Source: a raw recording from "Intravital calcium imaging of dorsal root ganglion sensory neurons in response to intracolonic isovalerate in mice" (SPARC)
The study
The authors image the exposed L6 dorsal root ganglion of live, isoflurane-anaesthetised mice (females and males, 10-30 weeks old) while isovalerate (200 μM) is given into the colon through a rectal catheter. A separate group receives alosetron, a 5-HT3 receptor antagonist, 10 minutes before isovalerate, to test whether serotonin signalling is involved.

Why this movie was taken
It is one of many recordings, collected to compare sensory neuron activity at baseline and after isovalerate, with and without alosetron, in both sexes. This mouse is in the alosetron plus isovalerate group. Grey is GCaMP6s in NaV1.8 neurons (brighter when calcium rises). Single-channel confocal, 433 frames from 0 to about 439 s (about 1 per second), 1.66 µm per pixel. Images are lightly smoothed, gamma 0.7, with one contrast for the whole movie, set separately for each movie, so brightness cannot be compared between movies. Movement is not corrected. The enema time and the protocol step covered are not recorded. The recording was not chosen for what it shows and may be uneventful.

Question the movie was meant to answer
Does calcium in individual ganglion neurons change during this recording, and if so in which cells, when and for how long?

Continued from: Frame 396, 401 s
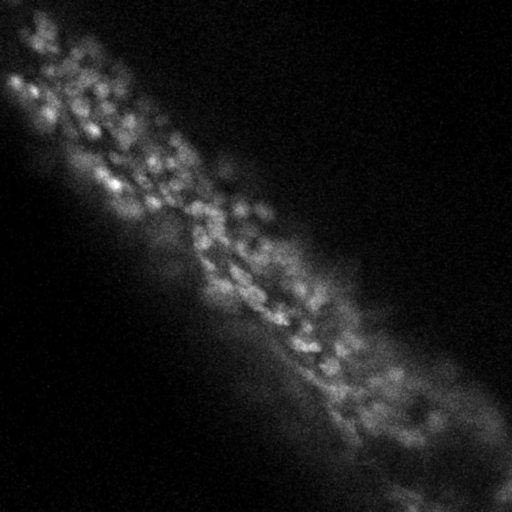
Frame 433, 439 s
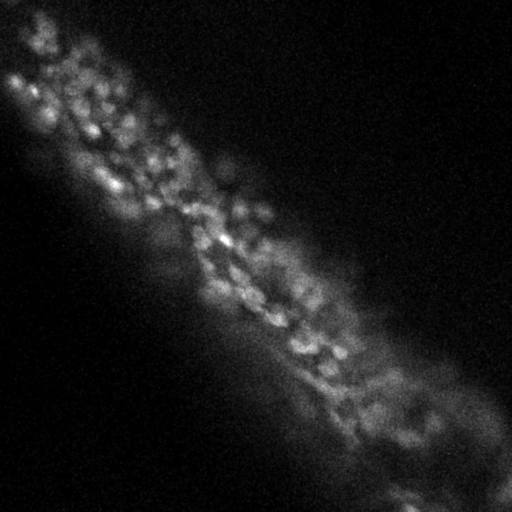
Individual neurons fire briefly to the end of the recording, with no build-up across the ganglion. The repeatedly active soma in the broad cell cluster flares at about 406 s and is at rest by 414 s, and the axon strand's far tip fires at 408-413 s. The rounded waist soma rises intensely at 426 s and has largely cleared by 433 s, while one end of the crescent-shaped pair brightens modestly. At 439 s the elongated profile touching the waist soma fires without it, as it has several times, so the two are separate neurons whose earlier joint flares may be chance or shared input. A small soma beside the pair and the soma capping it also brighten in the last seconds.

Over the movie, a minority of neurons show calcium rises, mostly lasting seconds and recurring at fixed sites, some at fairly regular intervals of half a minute to a minute and a half, while most hold their resting glow. Apart from two crowded spells near 164-178 and 287-305 s, the rate of firing is about the same early and late. That resembles ongoing activity, but without the enema or alosetron timing it shows neither a response to isovalerate nor a block of one.

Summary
NaV1.8 sensory neurons carry signals from peripheral endings toward the spinal cord. When spikes invade a soma, calcium enters and GCaMP6s brightens, then dims as calcium is cleared. Here most somata held a steady resting glow while a minority, about 45 sites, showed brief rises, probably spike bursts, that climbed within 1-2 s and typically halved in 2-4 s. About 30 of these sites fired three or more times. The rounded waist soma fired intensely eight times, and a broad-cluster soma, the axon strand's far tip, a round profile beside the strand and the outer-margin soma each fired at least five times. One neuron at the waist stayed raised from about 132 to 160 s. Onsets crowded together at 164-178 s across much of the ganglion, and in two waves at about 287-296 and 301-305 s in the waist and narrower-celled half, where the background glow also rose. The broad cluster stayed out of the later waves, and no rise spread through the whole ganglion. Colonic isovalerate should act partly through serotonin on 5-HT3 receptors, which alosetron blocks, but this recording does not show that pathway directly.

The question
Calcium does change in individual neurons, repeatedly and usually for about 3-10 s. The clearest cells are the rounded waist soma (from 52, 98, 172, 233, 290, 303, 368 and 425 s), a broad-cluster soma (66, 171, 252, 316 and 405 s), the strand's far tip (16, 85, 176, 240, 315 and 407 s), the round profile beside the strand (50, 135, 197, 265, 321 and 391 s) and the near member of the crescent-shaped pair (65 and 327 s). Firing was about equally frequent in the two halves of the movie, with no lasting step. Lateral drift was only a few micrometres, and fast rises with slow decays at fixed sites argue against focus as the main cause, although depth was not tracked. Another recording of this ganglion (Image4) shows rises at matching sites, several with similar spacing, which favours ongoing activity over a one-off response. Without enema timing or tracing of colonic neurons, the movie shows neither a response to isovalerate nor a block by alosetron.

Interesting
1. Firing clustered at 164-178 s and 287-305 s: up to 22 onsets fell within 15 s, more than 99% of tests in which each site's timing was shifted at random. This could mean shared pelvic input, body movement, a stimulus or weak coupling. Confidence in the clustering is fairly high, in any cause low. Logged enema times and body movement, then a gap-junction blocker, would help.

2. Several neurons burst almost regularly. A cell touching the waist soma fired about every 26 s (15-36 s), and the round profile about every 68 s (56-85 s). They may be spontaneously active or follow a slow peripheral rhythm such as bladder or colon contraction. Recurrence is nearly certain, the cause unknown. About 10% of DRG neurons were spontaneously active in control mice in another study, and lidocaine on the nerve silenced firing driven from an inflamed site [PMC11017743]. The same block, with bladder and colon pressure recorded, would test this.

3. The axon strand's far tip fired six times with typical calcium decay. This could be axonal calcium or a small soma in line with the strand. A calcium rise is nearly certain, its compartment is not. Fast volumetric imaging with a calcium-insensitive red marker would distinguish these.

